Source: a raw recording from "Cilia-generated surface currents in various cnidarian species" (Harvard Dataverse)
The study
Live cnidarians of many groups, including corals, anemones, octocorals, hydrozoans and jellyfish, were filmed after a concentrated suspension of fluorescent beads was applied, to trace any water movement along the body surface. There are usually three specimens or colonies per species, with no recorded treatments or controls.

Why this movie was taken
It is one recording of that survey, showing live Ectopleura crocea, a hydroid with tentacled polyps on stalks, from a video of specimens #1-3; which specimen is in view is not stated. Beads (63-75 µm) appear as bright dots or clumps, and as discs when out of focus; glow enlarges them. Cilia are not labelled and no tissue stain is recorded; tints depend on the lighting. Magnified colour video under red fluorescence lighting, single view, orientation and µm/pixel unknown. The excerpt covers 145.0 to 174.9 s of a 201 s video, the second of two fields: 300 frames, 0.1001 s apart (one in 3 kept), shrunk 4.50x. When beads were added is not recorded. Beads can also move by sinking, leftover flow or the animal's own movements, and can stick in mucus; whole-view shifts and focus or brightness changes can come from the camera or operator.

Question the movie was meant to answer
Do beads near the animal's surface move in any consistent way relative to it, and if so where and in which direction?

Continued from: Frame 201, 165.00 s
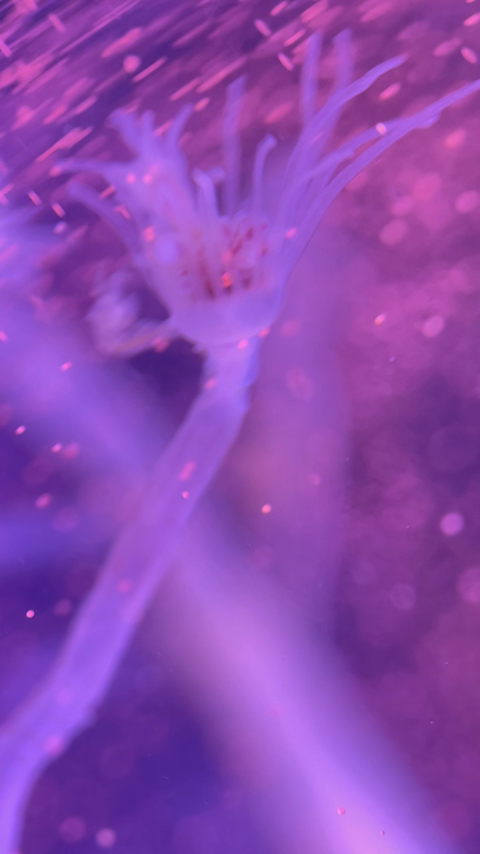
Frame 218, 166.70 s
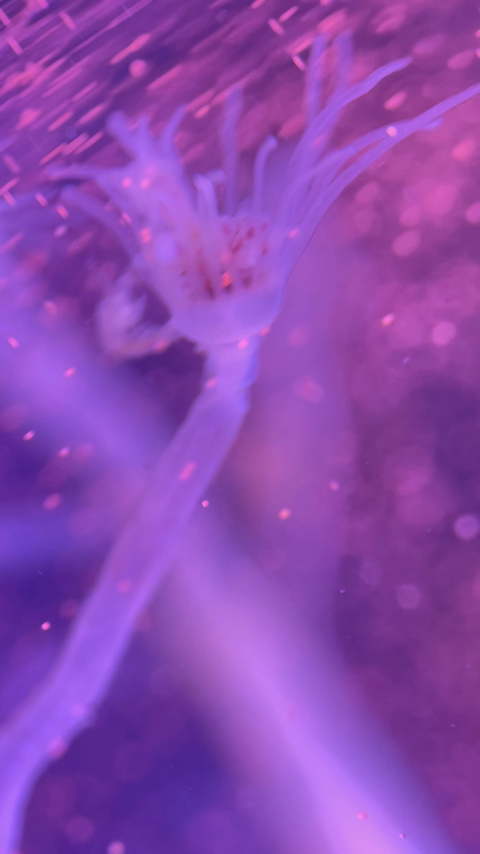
The outer tentacles nearest the side structure keep easing outward and down, though only slightly now, while the hydranth base and neck hold still. Their outward movement opposes the inward drift of nearby beads, so continued muscle relaxation after the earlier lift still fits best. The far tentacles barely shift, leaning slightly outward with the drift.

The side structure draws its hook inward, toward the crown base, and its pale tip stands up more distinctly inside the curve. Local beads drift inward too, so flow could help carry it, but its changing bend favours active curling. Beside it, an out-of-focus neighbour's tentacles also seem to spread toward the crown, though blur hides the cause.

The small bead crossing the mid-stalk has slid clear into open water, while its neighbours stay fixed. Several sharp beads beyond the lower stalk now outpace blurred ones. They continue obliquely across or away from the stalk without following its surface, so circulation remains likelier than ciliary transport. Beads lodged in the crown still make no progress toward the mouth.

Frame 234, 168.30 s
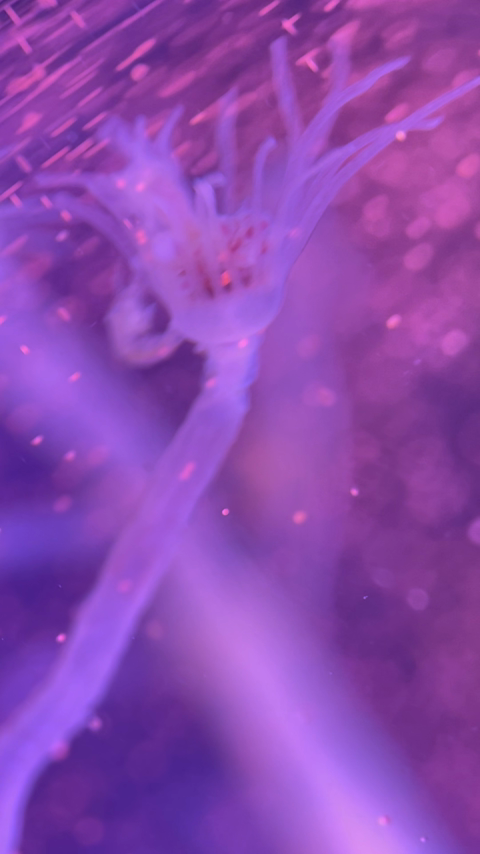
The hydranth bends one of its tall upright tentacles toward the side structure, sharply enough to separate it from the neighbour it stood beside. The tip holds until about 167.5 s, swings over mostly by 168.0 s, then slows, while the crown base and neighbouring tentacles barely move. Free beads drift the opposite way throughout, so one-sided muscle shortening probably drives the bend. It carries no visible bead inward, so this looks like posture adjustment rather than capture.

The outer tentacles on the side-structure side ease slightly farther outward, again against the drift. The side structure shifts inward and down about as far as nearby beads, so this step could be passive.

A bead overlying a long far-side tentacle slips to its lower edge as the tentacle stays put, so it is free or only loosely held. Sharp beads near the stalk now outpace most blurred ones, but approach on one side and depart on the other, cutting across the stalk. That still favours circulation over ciliary transport.

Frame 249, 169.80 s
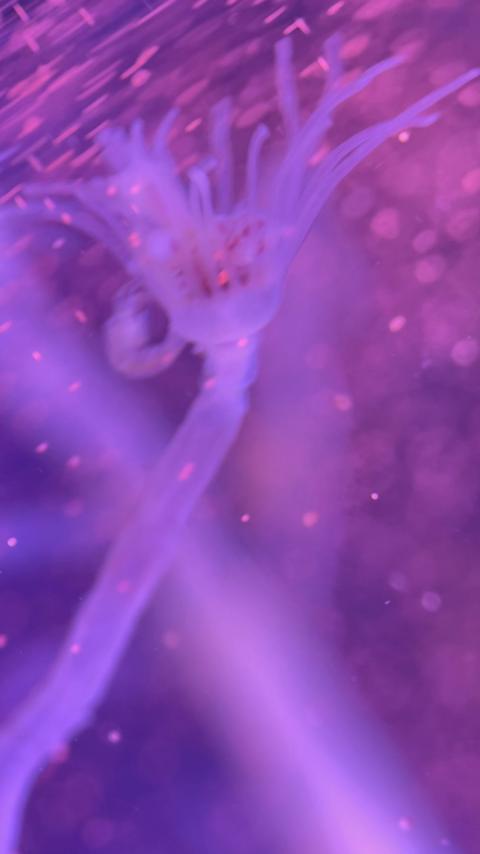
The hydranth flicks another tentacle on the side away from the side structure, without catching anything. One that had leaned outward among the long far-side tentacles holds until about 168.6 s, swings up beside its more upright neighbour by about 169.3 s, then stays there, while adjacent tentacles hardly move. Beads outside it drift outward and slightly down, so flow did not lift it; one-sided shortening of its muscle fibres is likelier. A bead comes into view as the tentacle moves away and does not follow, so it probably lay behind.

The hydranth also resumes its lean. The central column and the reddish tissue in the crown tilt toward the side structure again, much more than the rim and neck and against the bead drift, so active bending fits best. The side structure's hook opens gradually around a clearer gap, though its lower curve shifts down and inward like nearby beads, so active curling and drift may both contribute.

A sharp bead slides from open water across the lower stalk's edge while another beyond that stalk moves farther away. Beads fixed over the mid-stalk and neck stay put. This crossing pattern still favours circulation, with no sign of surface-driven transport.

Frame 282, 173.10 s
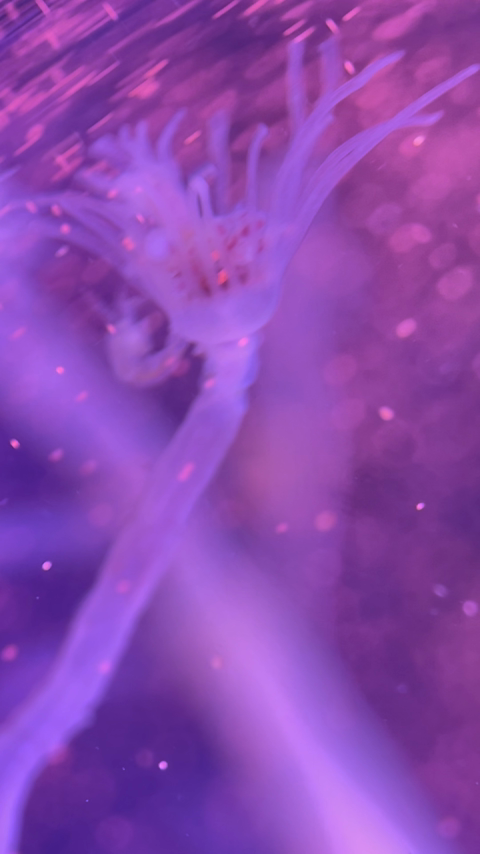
The side structure now repeatedly spreads and folds the fine projections at its tip. They unfold away from the crown by 172.0 s, fold back by about 172.6 s and spread again by 173.1 s, while its hooked lower body hardly moves. Nearby beads drift steadily inward, so flow does not explain the reversal. Fanning of thin appendages about once a second, on a curved body gripping at one end with a row of short projections along its inner side, makes a clinging crustacean likelier than a polyp, perhaps a caprellid amphipod. Caprellids are often abundant on other hydroids, where the colony is their habitat [PMC6074802]. A small polyp flexing its tentacles is not excluded through the blur.

On the same side, the hydranth gradually fans its clustered upper tentacles outward, opening gaps between their tips. That opposes the bead drift, so muscle relaxation or active bending is likelier than passive pushing. One small bead slips slightly downward over these tentacles, while others stay lodged and none is carried inward.

A bead crosses the lower stalk obliquely to its edge as others over the stalk stay fixed. Sharp beads on both sides drift the same way, mostly sideways, so circulation plus slight sinking still explains the movement better than ciliary transport.

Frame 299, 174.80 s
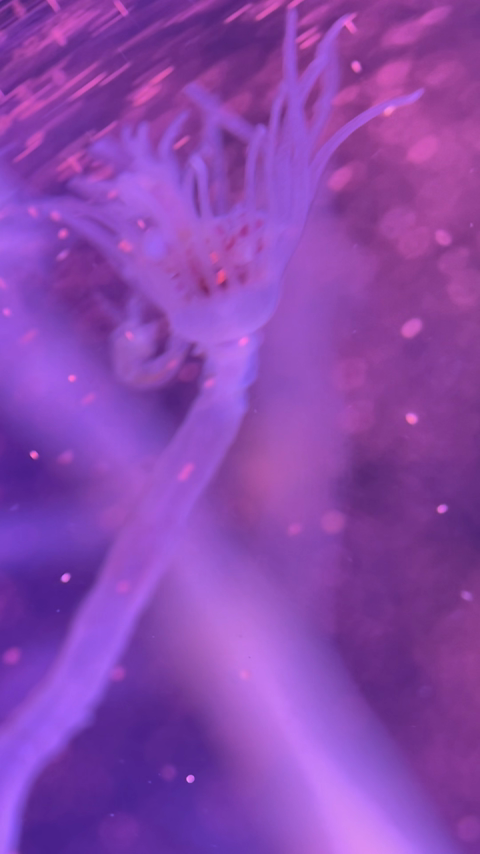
The hydranth makes its largest coordinated movement so far. Several long far-side tentacles begin gathering by about 174.2 s, then sweep upward and toward the crown axis, mostly by 174.5 s. One stays arched outward, while a tall upright one swings across toward the side structure. The base and neck hold still, and most nearby beads keep drifting outward, so flow did not drive this. Neighbouring tentacles probably shortened their inner muscle fibres together. In related *Tubularia*, nerve networks coordinate whole-hydranth "concerts", but here the tentacles nearest the side structure barely respond, so this is a partial response at most. The side structure meanwhile keeps fanning: its tip projections fold, spread again around 174.1 s, fold, and reopen by the end.

One bead beside an outstretched tip stays nearly still until the sweep, then moves upward and inward against the drift. It was probably dragged in the tentacle's wake or caught on it, though it does not reach the mouth. This is the clearest animal-driven bead movement, and it is muscular rather than ciliary.

Sharp beads on both sides still drift sideways and slightly down, one reaching the lower stalk's edge, while adhering ones stay put, with no surface-hugging current evident.

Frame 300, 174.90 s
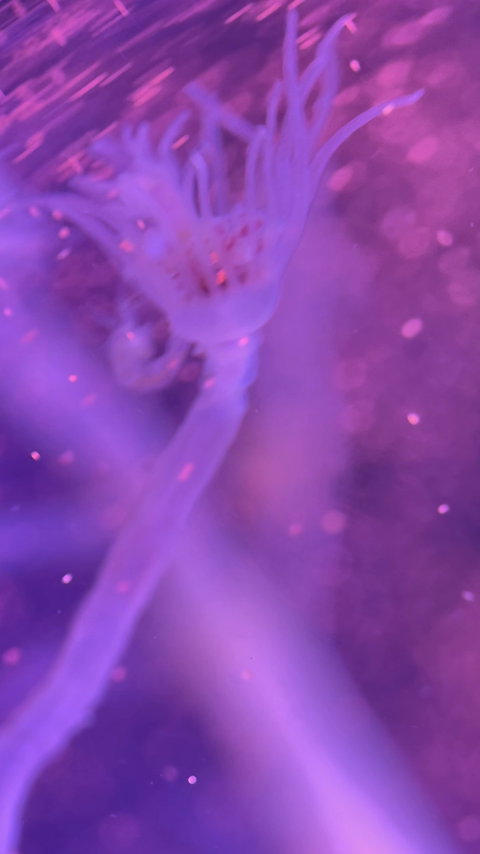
The hydranth mostly holds the gathered posture its far-side tentacles have just reached. In this 0.1 s the long tentacles neither sweep farther nor spring back, so their muscles are probably keeping tension rather than relaxing at once. One slender shorter tentacle beside them is still sliding toward the crown axis, so the response is not quite finished. The crown base and neck stay still.

The bead disturbed by the sweep still shifts slightly inward, although the arched tentacle beside it has essentially stopped and most other free beads move the opposite way. That makes residual water motion in the tentacles' wake likelier than attachment to a tentacle, but the shift is tiny. The side structure's fine projections are open again, blurred by movement or focus; its hooked body stays put.

Sharp beads on both sides of the stalk edge sideways together, while those over the crown and stalk keep their places. So the excerpt ends with broad circulation, slight sinking and brief tentacle-driven stirring accounting for the bead movement. No consistent current hugging the surface is visible, though a weak one could be hidden by this drift.

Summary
*Ectopleura crocea* holds its stinging tentacles in open water on a stalked hydranth, so food can arrive with ambient flow. Throughout 145.0-174.9 s the hydranth stayed open, with no whole-polyp contraction or visible swallowing. It was not still: its central column leaned toward the side structure by about a fifth of the crown-base width by 160.5 s, eased back slightly until about 163 s, then leaned on to about a quarter, while the rim and neck shifted far less. From 150 s this ran against the bead drift, so it was probably active bending. Brisker movements interrupted it: single tentacles lifted or bent at 156.4-157.0, 160.9-161.3, 167.5-168.0 and 168.6-169.3 s, and two neighbours rose at 162.0-162.7 s. Several far-side tentacles swept upward and inward at 174.2-174.5 s. One-sided muscle shortening probably drove these, because nearby beads mostly moved differently.

The side structure rose, sagged, hooked tightly by 159.0 s, then partly opened and closed; from about 172 s its fine tip projections spread and folded roughly once a second. Free beads first drifted slowly downward with opposing sideways motion. The sharp ones reversed at about 148-150 s, and from then nearly all drifted sideways together, the sharp ones' speed roughly tripling by the end. Some beads stayed on the crown and stalk; none was seen reaching the mouth.

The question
This movie answers partly. Free beads moved consistently past the animal, but I saw no consistent transport along its surface. Beads cut obliquely across the stalk, approaching on one side and leaving on the other (157-160 and 165-175 s), while several beads over the stalk stayed put (compare 151.4, 159.0, 166.7 and 174.9 s). Drift changed direction over time and reached open water, so circulation plus sinking explains it best. Beads over the crown base moved with the leaning tissue; two also closed together over the 30 s, more than ten times slower than the final free drift. Markings around them shifted as well, so rolling of the hydranth is likelier than transport. The clearest animal-driven bead motion was one bead pulled inward at about 174.5 s by a tentacle sweep. A weak ciliary current remains possible, because depth is unresolved, the drift could mask it and stuck beads cannot report flow.

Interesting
The tentacles mostly moved singly, then several swept together at 174.2-174.5 s while those nearest the side structure barely responded. This could reflect local control with occasional wider nerve-net coordination. I am fairly confident of muscular movement, but not of its control or trigger. Longer recordings with and without beads, paired with electrical recording or calcium imaging, would test this.

The hooked side structure is probably a clinging crustacean, perhaps a caprellid living on the hydroid: it has a row of projections along its inner side and fans thin appendages rhythmically. In the earlier field of this video, a similar pale, hooked body peels away from another polyp's stalk and swings about while anchored at one end, which a polyp bud would not do. Caprellids are abundant on some other hydroids [PMC6074802]. The hydranth leaned toward it, so it may be tugging or irritating its host, but the movie cannot show that. Refocusing, collecting it, or filming polyps without one would settle both points.

Beads lodged over the crown and stalk were neither visibly swallowed nor cleared in 30 s. Mucus or surface adhesion could hold them, and the polyp may ignore inert particles. Persistence is clear for several, but contact and cause are not. Side-view imaging, mucus staining, gentle rinsing, and comparing plain with prey-extract-coated beads would test these ideas.

